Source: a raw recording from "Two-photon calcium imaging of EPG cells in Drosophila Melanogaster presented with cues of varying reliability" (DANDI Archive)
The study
The authors image EPG (head-direction, or compass) neurons in Drosophila given direction cues of varying reliability, and ask how cue reliability shapes the head-direction signal and how cues are combined and learned.

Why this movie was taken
It is one of many recordings across flies and cue conditions. A head-fixed adult female (fly 43, 60D05/GCaMP7f) walks on an air-supported ball with a bright stripe and wind together, both in closed loop (moving with her turns). EPG axons in the protocerebral bridge run across the frame; each half maps the full circle of directions. GCaMP7f brightens with calcium, a proxy for activity. Top: fluorescence, mean of 12 planes. Bottom: rise above each pixel's 20th percentile in the clip, more smoothed; leftover brain movement also shows there. 183 frames, about 0.33 s apart (3 volumes averaged), 0 to 59.49 s; scale not recorded. Recorded cumulative heading varies from 0 to 232 degrees until about 21 s, stays near 106-109 from 22.5 to 45 s, then varies again, ending at 168 at 58.5 s. Depth is lost by plane averaging; in-plane motion was corrected, bleaching was not; the view is rotated and may be mirrored. The clip had the most turning of three random stretches.

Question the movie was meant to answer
How does EPG activity across the bridge relate to the fly's heading when both cues are present?

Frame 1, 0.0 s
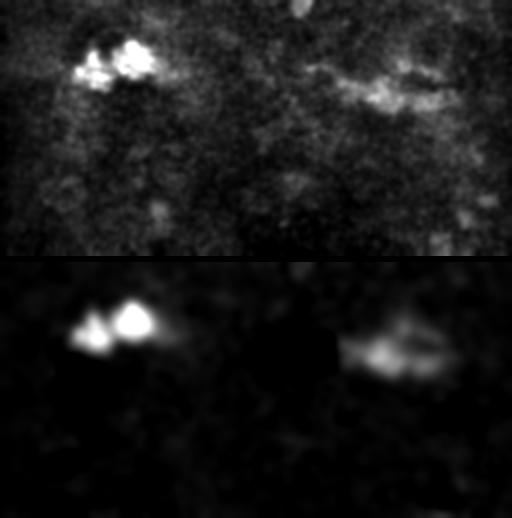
EPG neurons form the fly's compass. Each has its dendrites in one wedge of the ring-shaped ellipsoid body and sends an axon to one glomerulus of the protocerebral bridge, so each bridge half carries a full map of direction. In other work, local excitation and broad inhibition hold this network to a single bump of activity, which becomes one bump in each bridge half. Turning signals, largely through the PEN neurons, push the bump around the ring, while visual and wind inputs, relayed by inhibitory ring neurons, anchor it to the outside world. Here stripe and wind turn together with the fly, so the test is whether the bump follows her heading when both cues agree.

At the start the compass is already active: calcium is high in a restricted group of EPG axons in each half, with little signal around the midline. In one half, two neighbouring clusters, probably adjacent glomeruli, are strongly active; in the other, activity is weaker and spread over more of the arm. Both groups rise above their own low-activity baseline, so this is more than resting fluorescence. The imbalance may come from uneven GCaMP7f expression or depth averaging rather than different firing. One frame cannot tell which heading this pattern encodes.

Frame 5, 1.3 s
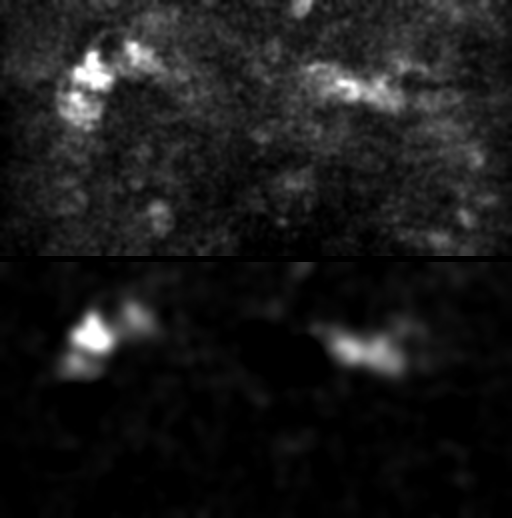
The compass bump moves by about one glomerulus within 1.3 s, more than the fly's recorded turn would predict. In one half of the bridge, the EPG axons of the cluster nearer the midline dim after about 0.3 s to less than half their earlier rise, their lateral neighbours stay strongly active, and a third, more lateral cluster switches on by 1.0-1.3 s. In the other half, the lateral axons dim while those nearer the midline brighten. Activity therefore shifts outward in one half and inward in the other, the same direction across the bridge, as expected for two copies of one ring representation.

Activity passes to neighbouring axons rather than jumping; with about eight glomeruli per half, the shift is near 40 degrees. Recorded heading rises only from 0 to 8 degrees by 1.5 s, so direction agrees but size does not. A brief turn may have fallen between heading readings, or the bump may have drifted against the world before settling. PEN input probably excites the leading side while inhibition quiets the trailing side; the lingering trailing signal may partly be slow GCaMP7f decay.

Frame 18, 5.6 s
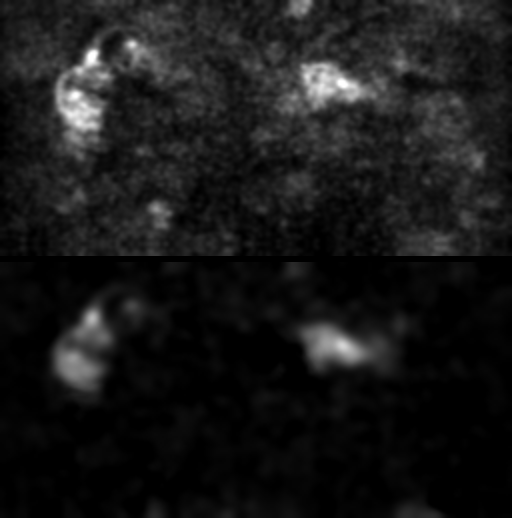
The compass bump first rocks about one position, then moves on as the fly turns. Until 4.9 s the middle EPG cluster in one half stays strongly active while its neighbours trade activity: the medial one strengthens at 2.0 s and most at 4.2-4.6 s, the lateral one at 2.6-3.3 s. The other half shows matching shifts. Recorded heading stays between 5 and 11 degrees, so this rocking by up to a glomerulus is mostly network noise or turns too brief for the readings; it also partly reverses the shift seen by 1.3 s.

Between 4.9 and 5.6 s the bump makes a larger step, about 45 degrees: the medial cluster nearly falls silent, the middle one dims and the lateral one dominates, while activity in the other half withdraws toward the midline. Heading reads 5 degrees at 4.5 s and 52 at 6.0 s, so bump and fly turn by similar amounts, probably through PEN input. Cell-like spots blur but stay put, arguing against sideways brain movement, though a focus change could add to the dimming. Because axons dim within about 0.7 s, the earlier shared activity was probably sustained firing, not just slow GCaMP7f decay.

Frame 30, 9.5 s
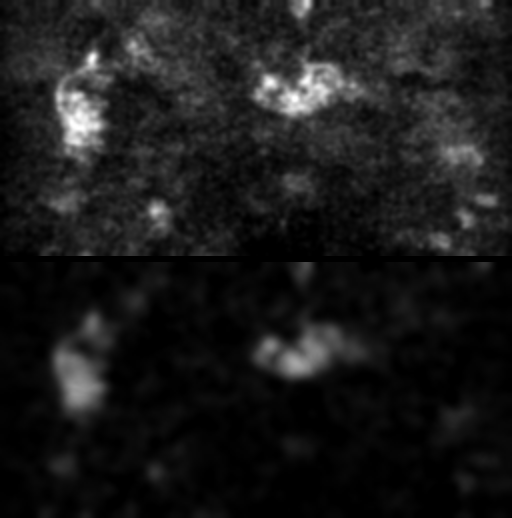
The compass bump holds its new position, slips back once, then returns and goes slightly further. From 6.2 to 8.2 s the lateral EPG cluster stays dominant in one half, while activity in the other extends toward the midline; recorded heading is steady at 52-47 degrees. At 8.5-8.8 s the middle cluster becomes the strongest and the other half's activity moves outward, so both copies reverse together by more than half a glomerulus. By 9.5 s the middle cluster has faded, the lateral one dominates further out, and axons nearest the midline in the other half have switched on.

Heading reads 47 degrees at both 7.5 and 9.0 s, so the slip was either a turn and counter-turn between readings or a brief departure of the bump from heading. The advance by 9.5 s fits a new turn, as heading rises from 47 to 88 between 9.0 and 10.5 s, probably driving PEN input. The brightness at 8.8 s needs no faster turning, because this middle cluster was just as bright whenever the bump sat on it before 5 s; its axons may simply express more GCaMP7f or lie better in the imaged planes. Cell-like spots sharpen after 5.6 s, so focus did change then, but the shifted bump persisted, supporting real movement. A faint far-lateral rise in the second half could be the map beginning to wrap around.

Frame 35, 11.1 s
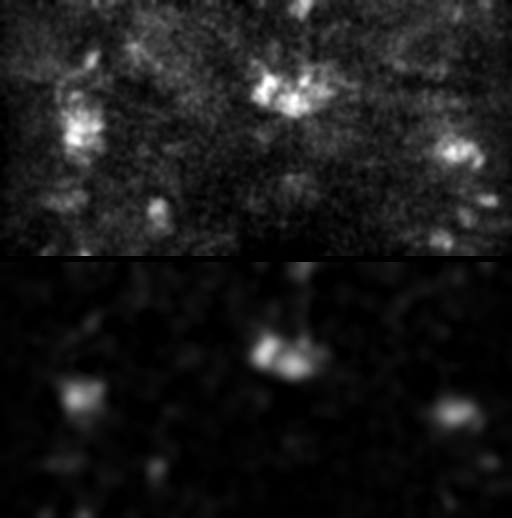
The compass bump keeps moving the same way and has now reached the seam of the bridge map, where the far-lateral axons of one half encode directions next to those at its midline end. In the first half, the inner part of the lateral EPG cluster falls quiet and activity concentrates further out. Near the midline, axons on the trailing side fade while the leading ones brighten, possibly crossing into the first half. The far-lateral axons of the second half strengthen at 9.8 s, pause until 10.5 s, then become strongly active by 11.1 s.

This supports the earlier wrap-around guess: three active sites still fit a single ring bump, with both lateral ends and the midline representing neighbouring directions. Axons dim and brighten together while nearby cell-like spots stay fairly steady, so focus alone is unlikely. The gradual handover is about 30 degrees, and recorded heading rises from 47 degrees at 9.0 s to 88 at 10.5 s in the same direction, so a continuing turn, probably driven through PEN neurons, explains it.

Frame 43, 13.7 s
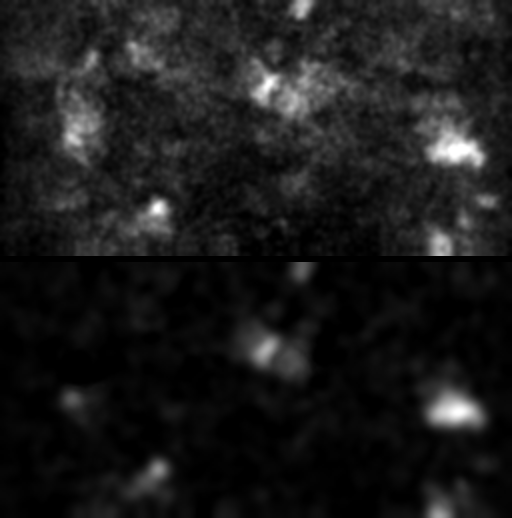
The compass bump pauses at the seam of the bridge map, then moves through it in the same direction as before. Until 12.4 s the EPG axons at both lateral ends and the midline stay active with only small shifts. The fly was still turning, since recorded heading goes from 88 degrees at 10.5 s to 124 at 12.0 s; the bump had been slightly ahead of her heading, so this looks like heading catching up. From 12.7 s the far-lateral axons of the second half strengthen, while that half's midline axons and the first half's lateral cluster fade. By 13.7 s that lateral cluster is nearly quiet, and midline activity favours the first half's innermost axons.

Each half is thus handing the bump from one end of its map to the other, which strengthens the wrap-around reading. The step of nearly 30 degrees fits heading rising on to 145 by 13.5 s, probably with PEN input recruiting the leading axons while inhibition quiets the trailing ones. Nearby cell-like spots also change, so tilt or focus may exaggerate the imbalance, but one spot brightened by 12.1 s, before the axons beside it, and another brightened as its neighbouring axons dimmed.

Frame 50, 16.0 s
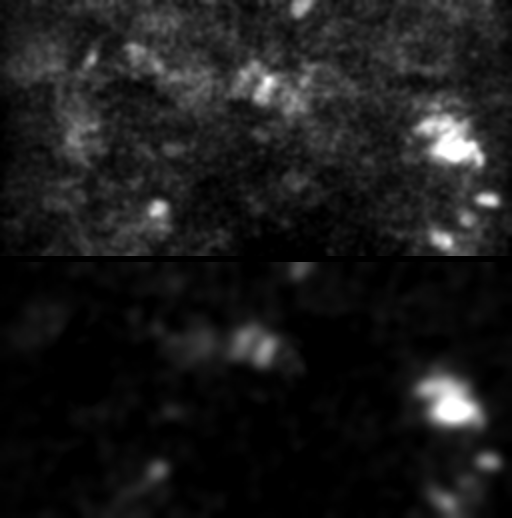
The compass bump finishes handing over from one end of each half-map to the other, first slowly and then in a quick step. From 14.1 s, axons just inside the far-lateral cluster of the second half join in. They weaken somewhat by 15.7 s, while the midline barely changes; heading too is almost still then, 145 degrees at 13.5 s and 148 at 15.0 s. Between 15.7 and 16.0 s the inner part of that lateral group brightens by about half and the far-lateral part slightly, the second half's innermost axons nearly fall silent, and activity near the midline spreads outward into the first half, with a faint new patch further along its arm.

Both copies are moving in the earlier direction, and the first half's old lateral site stays quiet, supporting wrap-around. Heading reaches 186 degrees by 16.5 s, so the quick step coincides with a real turn, probably relayed by PEN input. Nearby cell-like spots brighten at 14.1 and 16.0 s too, so focus may add to the lateral increase, or they may be EPG cell bodies; simultaneous gains and losses within the midline group still favour real movement.

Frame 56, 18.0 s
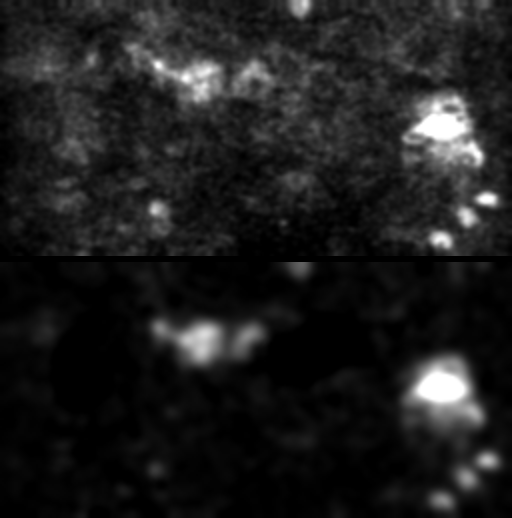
The compass bump advances, slips back, then steps further in its earlier direction. By 16.7 s, EPG axons in the first half's patch beyond the midline strengthen as the inner part of the second half's lateral group gains activity. Both shifts weaken at 17.0 s and reverse by 17.3 s: the patch dims, axons nearest the midline brighten, the far-lateral part of that group regains dominance, and the first half's old lateral site faintly reappears. Its return with the backward shift supports the wrap-around reading.

From 17.3 to 18.0 s, the patch becomes the first half's strongest site, axons on the trailing side of the midline group fall quiet, and the second half's inner lateral axons take over. The net shift is near one glomerulus, about 40 degrees, and recorded heading rises by 46, from 186 at 16.5 s to 232 at 18.0 s. PEN input during that turn probably drives it; the slip at 17.3 s could be a brief counter-turn missed between readings. One of three cell-like spots brightens more clearly than its neighbours, so it may be an active EPG cell body, though focus could contribute.

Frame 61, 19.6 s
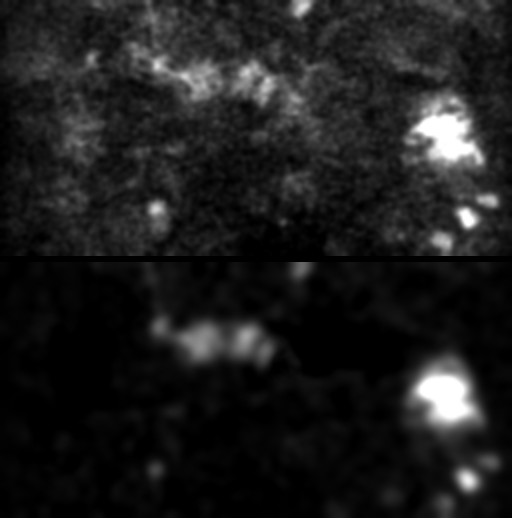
The compass bump holds for more than a second, then slips backward in one quick step. Until 19.3 s the inner lateral EPG axons of the second half and the patch in the first half stay dominant, and the far-lateral axons fall quieter by 19.0 s. Between 19.3 and 19.6 s those far-lateral axons become strongly active alongside their inner neighbours, while the patch dims and axons nearest the midline brighten, including some on the trailing side that had gone quiet.

Both copies reverse together, and recorded heading reverses too, from 232 degrees at 18.0 s to 185 at 19.5 s. By 19.6 s the bump has shifted back less than half a glomerulus, so it trails the turn by roughly 30 degrees. The fly may have turned late in that gap, with slow GCaMP7f decay and volume averaging making the bump seem to lag by a few tenths of a second. PEN input probably relays the turn. Of the three cell-like spots, the middle one brightens from 18.0 s while its neighbours fade, which focus alone explains poorly and which favours EPG cell bodies with separate activity.

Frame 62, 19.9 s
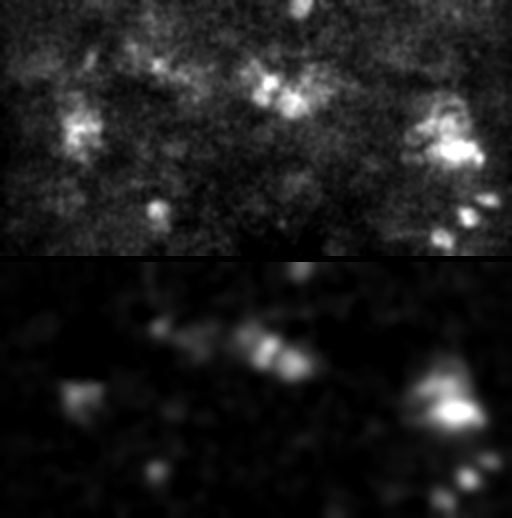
The compass bump continues its quick backward slip, returning to the seam of the bridge map. In the second half, the inner lateral EPG axons dim sharply within 0.3 s while the far-lateral ones stay strongly active, and in the first half the patch beyond the midline fades to a remnant. Activity moves back across the midline onto the trailing side, brightening the second half's innermost axons, and the first half's old lateral site switches on again.

The pattern again resembles the seam position seen around 11-14 s, now approached from the opposite direction, which strengthens the wrap-around reading. Together with the 19.6 s step, the reversal is nearly one and a half glomeruli, so it is larger than a brief slip. It follows a real backward turn: recorded heading had fallen to 185 degrees by 19.5 s and reads 103 at 21.0 s. A fast turn relayed by PEN input would explain it, with inhibition silencing the axons left behind, and the bump now catches up with her heading. Opposite changes at several sites, with nearby cell-like spots staying in place, make focus or drift unlikely as the main cause.

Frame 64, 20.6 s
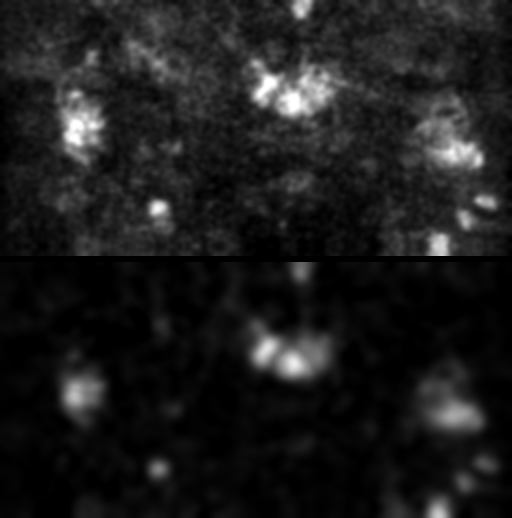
The compass bump keeps slipping backward through the seam of the bridge map, now as a gradual handover. In the second half, the far-lateral EPG axons weaken step by step from 19.9 to 20.6 s and their inner neighbours dim further, while that half's innermost axons by the midline brighten and recruit the next axons outward. In the first half, the remnant patch nearly disappears and the old lateral site strengthens steadily.

Both copies thus retreat together, reversing the order of the 12.4-16.0 s crossing, by nearly one glomerulus. Recorded heading falls 82 degrees between 19.5 and 21.0 s, and the bump retreats by a similar amount over that turn, most of it by 20.6 s. A continuing turn relayed by PEN input explains this, with slow GCaMP7f decay perhaps prolonging the far-lateral signal. The cell-like spots dim and blur or smear at 20.3 s, so the brain probably moved briefly, but two partly resharpen by 20.6 s while the axonal shift continues, favouring real activity. Recorded heading is steady from 22.5 s, so the bump should soon settle if it follows heading.

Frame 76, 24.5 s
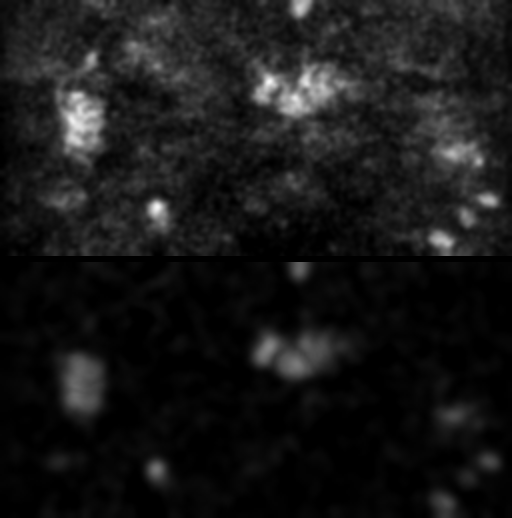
The compass bump slows and nearly settles after slipping slightly further back, as expected if it follows heading: the recorded heading is 103 degrees at 21.0 s and steady at 106-107 from 22.5 s. Until 22.6 s, far-lateral EPG axons in the second half fade while the first half's lateral cluster stays strongly active. Midline activity begins reaching outward into the second half. After that, shifts are mostly below one glomerulus: the far-lateral axons recover at 23.2 s and fade again, while the outward extension weakens and returns. By 24.5 s the first half's lateral activity also spreads toward its inner axons.

The bump stops when the fly stops turning, and it lies close to where it was when she passed the same heading near 11 s, as a stable offset would give. Reduced PEN drive and the steady stripe and wind probably hold it in place; the remaining rocking may be network noise or tiny turns. Midline activity is weaker than at 20.6 s, and bump amplitude falls with slower turning in other work (PMC5440168), but brain movement could contribute, since one cell-like spot changes shape by 21.9 s.

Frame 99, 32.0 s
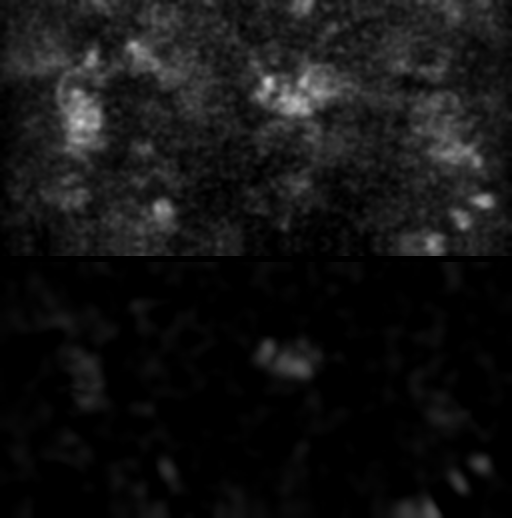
The compass bump holds its position but loses strength, consistent with a fly that has stopped turning; recorded heading stays near 106-109 degrees throughout. The same three seam sites carry the signal: the first half's lateral EPG cluster, the midline axons and, weakly, the second half's far-lateral axons. Most of the loss comes between 24.5 and about 28 s, as the lateral cluster falls close to baseline and the midline group's extension into the second half drops out. The core midline axons then stay modestly active through 32.0 s, with no clear shift to neighbours.

Less turning-related drive, including PEN input, probably lowers EPG firing while recurrent excitation and steady cues keep the bump in place. The seconds-long decline is too slow for GCaMP7f decay alone, though bleaching or focus may contribute. One cell-like spot dims in parallel, fitting either an EPG cell body or a focus change. At 32.0 s the spots are displaced, so brain movement makes that frame's final weakening unreliable.

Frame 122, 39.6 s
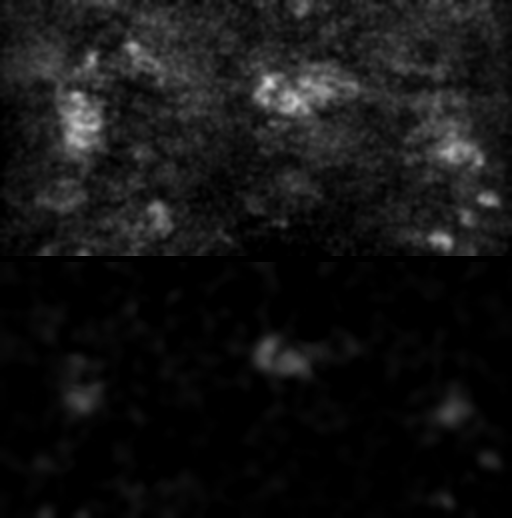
The compass still points the same way: the EPG bump stays at the seam of the bridge map, with its midline part modestly active and no lasting shift to neighbouring axons, while recorded heading remains near 109 degrees. Its strength hardly changes and remains well below half of its level at 24 s. The two lateral ends, nearly at baseline at 32.0 s, return to about their level of 28-30 s. The far-lateral axons beside the three cell-like spots rise mainly between 34.0 and 35.6 s, just as the spots move back to their usual place, so most of this apparent recovery is the brain returning rather than EPG firing increasing. A slight later gain, shared by the midline axons, leaves the bump weak.

Recurrent excitation and the unmoving stripe and wind probably sustain this weak but stable bump, and low turning drive probably keeps it weak. Its position wanders by only a few degrees, far less than a glomerulus, so faint activity still holds the direction precisely. The seam position pairs with about 109 degrees, as it did when the fly passed similar headings before 21 s.

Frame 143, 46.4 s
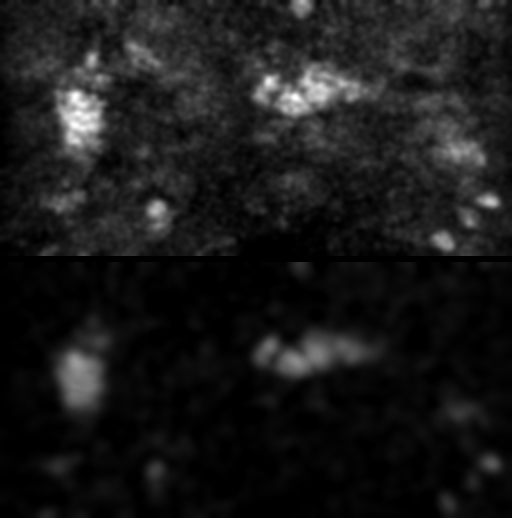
The compass bump leaves its long pause: EPG activity first strengthens, then shifts backward, the direction last seen at 19.6-24.5 s. Until 43.1 s the bump stays weak at the seam. From 44.1 s the first half's lateral cluster and the midline group brighten. By 45.1 s midline activity reaches outward into the second half, and the first half's activity spreads toward its inner axons; by 46.4 s the bump is more than twice as strong as during the pause.

The midline's trailing axons stay active, so the bump broadens and moves by less than half a glomerulus. Recorded heading stays at 109 degrees until 45 s, then reads 97 at 46.5 s: a backward turn of 12 degrees, similar to the bump's 15 to 20. The fit suggests that a small new turn drives PEN input, while the earlier strengthening may reflect arousal, walking forward, or small movements that leave heading unchanged. Cell-like spots sharpen at 46.4 s, so focus may add brightness, but the gain is largest in the axons on the leading side and almost absent at the second half's far-lateral end, which favours real activity.

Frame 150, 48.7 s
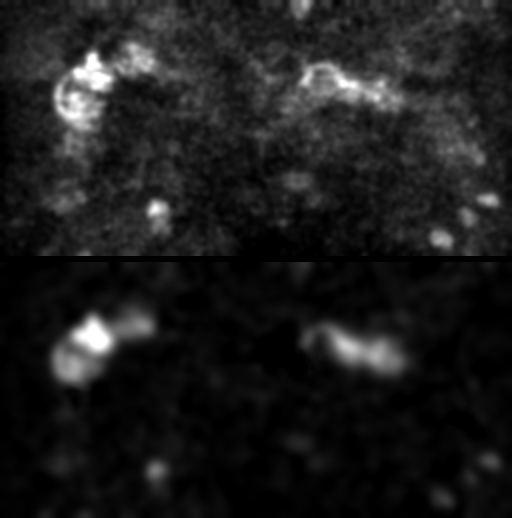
The compass bump moves backward, briefly reverses, then moves further backward in a quick step. By 47.1 s, EPG axons just medial to the first half's lateral cluster brighten while the midline's trailing axons dim. By 47.7-48.0 s this is undone: the trailing axons recover and the second half's far-lateral axons switch on, again tying that end to the midline. Between 48.0 and 48.7 s those two sites fall nearly silent, the first half's medial neighbour becomes its strongest site with a further inner cluster joining it, and midline activity moves outward along the second half.

The final step is close to two glomeruli, about 80 degrees, and carries the bump off the seam toward the clusters active early in the movie. Heading reads 97 degrees at 46.5 s, 101 at 48.0 s and 50 at 49.5 s, so the small reversal and the large backward step both have the right direction; the bump overshoots the recorded turn of about 50 degrees by some 30. PEN input during fast turning probably drives the step. Its bright peak lies on the same axons that were brightest early in the movie, so it may reflect that site rather than stronger firing. Nearby cell-like spots barely move, favouring real activity.

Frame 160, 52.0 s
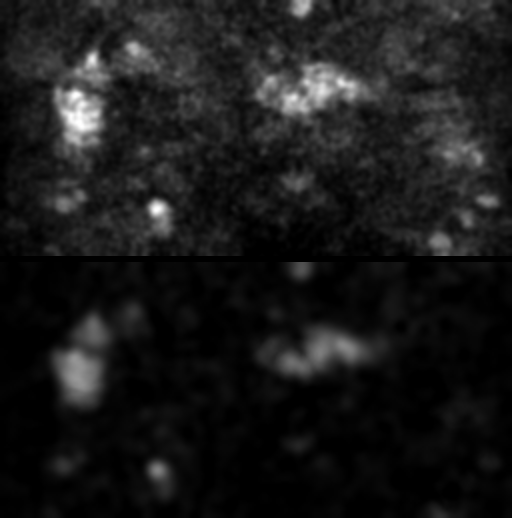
The compass bump creeps slightly further backward, then swings forward toward the seam of the bridge map. From 48.7 to 51.3 s, EPG activity in the first half shifts from the lateral cluster toward its two medial neighbours, the innermost of which strengthens by 50.0 s. In the second half, axons near the midline fade and those further out dominate. This gradual shift, under half a glomerulus, goes with a slow turn: heading reads 50 degrees at 49.5 s and 39 at 51.0 s.

Between 51.3 and 52.0 s both copies reverse: the lateral cluster takes over as its medial neighbours dim, and the second half's activity returns to the midline, recruiting the innermost axons. The step is about one and a half glomeruli, near 70 degrees. Heading rises from 39 degrees at 51.0 s to 103 at 52.5 s, a turn of 64, so a quick counter-turn probably drives PEN input the other way. The peak rise above baseline falls, because averaging volumes spreads a moving bump over more axons or because the bump leaves its brightest cluster. Cell-like spots hardly move, so displacement is an unlikely cause.

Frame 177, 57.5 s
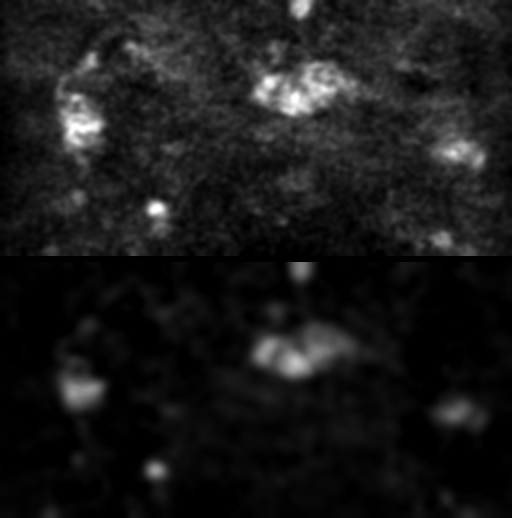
The compass bump completes its forward swing, backs away from the seam of the bridge map, then swings forward again. At 52.3-52.6 s the second half's far-lateral EPG axons switch on and the midline's innermost axons peak, with heading at 103 degrees at 52.5 s. By 53.6 s both have dimmed and the bump has moved back about half a glomerulus; heading falls to 66 by 54.0 s. Until 55.6 s the first half's lateral cluster and the midline axons share a weaker bump with only small shifts, while heading stays at 65-66. By 56.5 s the rise in the lateral cluster falls below that in its medial neighbour and midline activity leans into the second half.

At 57.5 s both copies have reversed: the medial neighbour is nearly silent, the outer lateral cluster and the first half's innermost axons brighten, and the second half's far-lateral axons switch on. This last step is about one glomerulus. Heading had begun to rise, to 80 degrees at 57.0 s, so a quick turn relayed by PEN input explains it. The bump again resembles its position during the pause near 109 degrees, as expected if the fly is passing that heading. Two of three cell-like spots fade by 55.6 s, so focus may have changed, but others hold steady while the axons shift.

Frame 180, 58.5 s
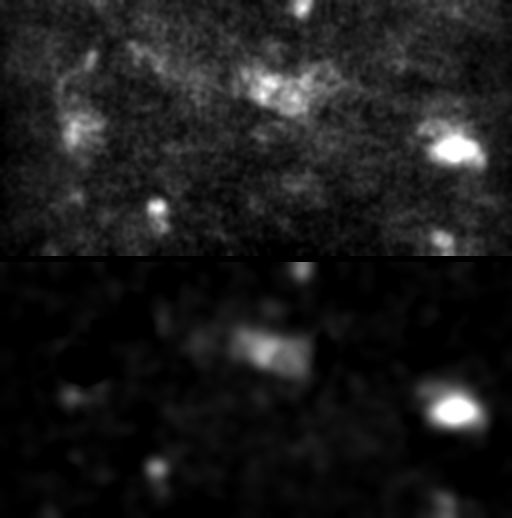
The compass bump moves on through the seam of the bridge map in its forward direction, as the heading reading of 168 degrees at 58.5 s led us to expect. It advances slightly by 57.9 s, holds at 58.2 s, then steps within about 0.3 s. The second half's far-lateral EPG axons become by far the strongest site, with inner neighbours joining weakly. The first half's lateral cluster falls close to baseline, and midline activity leaves the trailing axons and spreads into the first half.

The bump now lies roughly one glomerulus past its pause position near 109 degrees. A fixed offset predicts nearly one and a half, so the shortfall is only about 15 degrees, within the scatter between bump and heading seen through the movie; lag of the calcium signal during a fast turn may explain it. Heading rises 88 degrees between 57.0 and 58.5 s, and PEN input during that turn probably drives the step. The high peak sits on axons that are bright whenever the bump reaches them. Cell-like spots stay in place, favouring real movement.

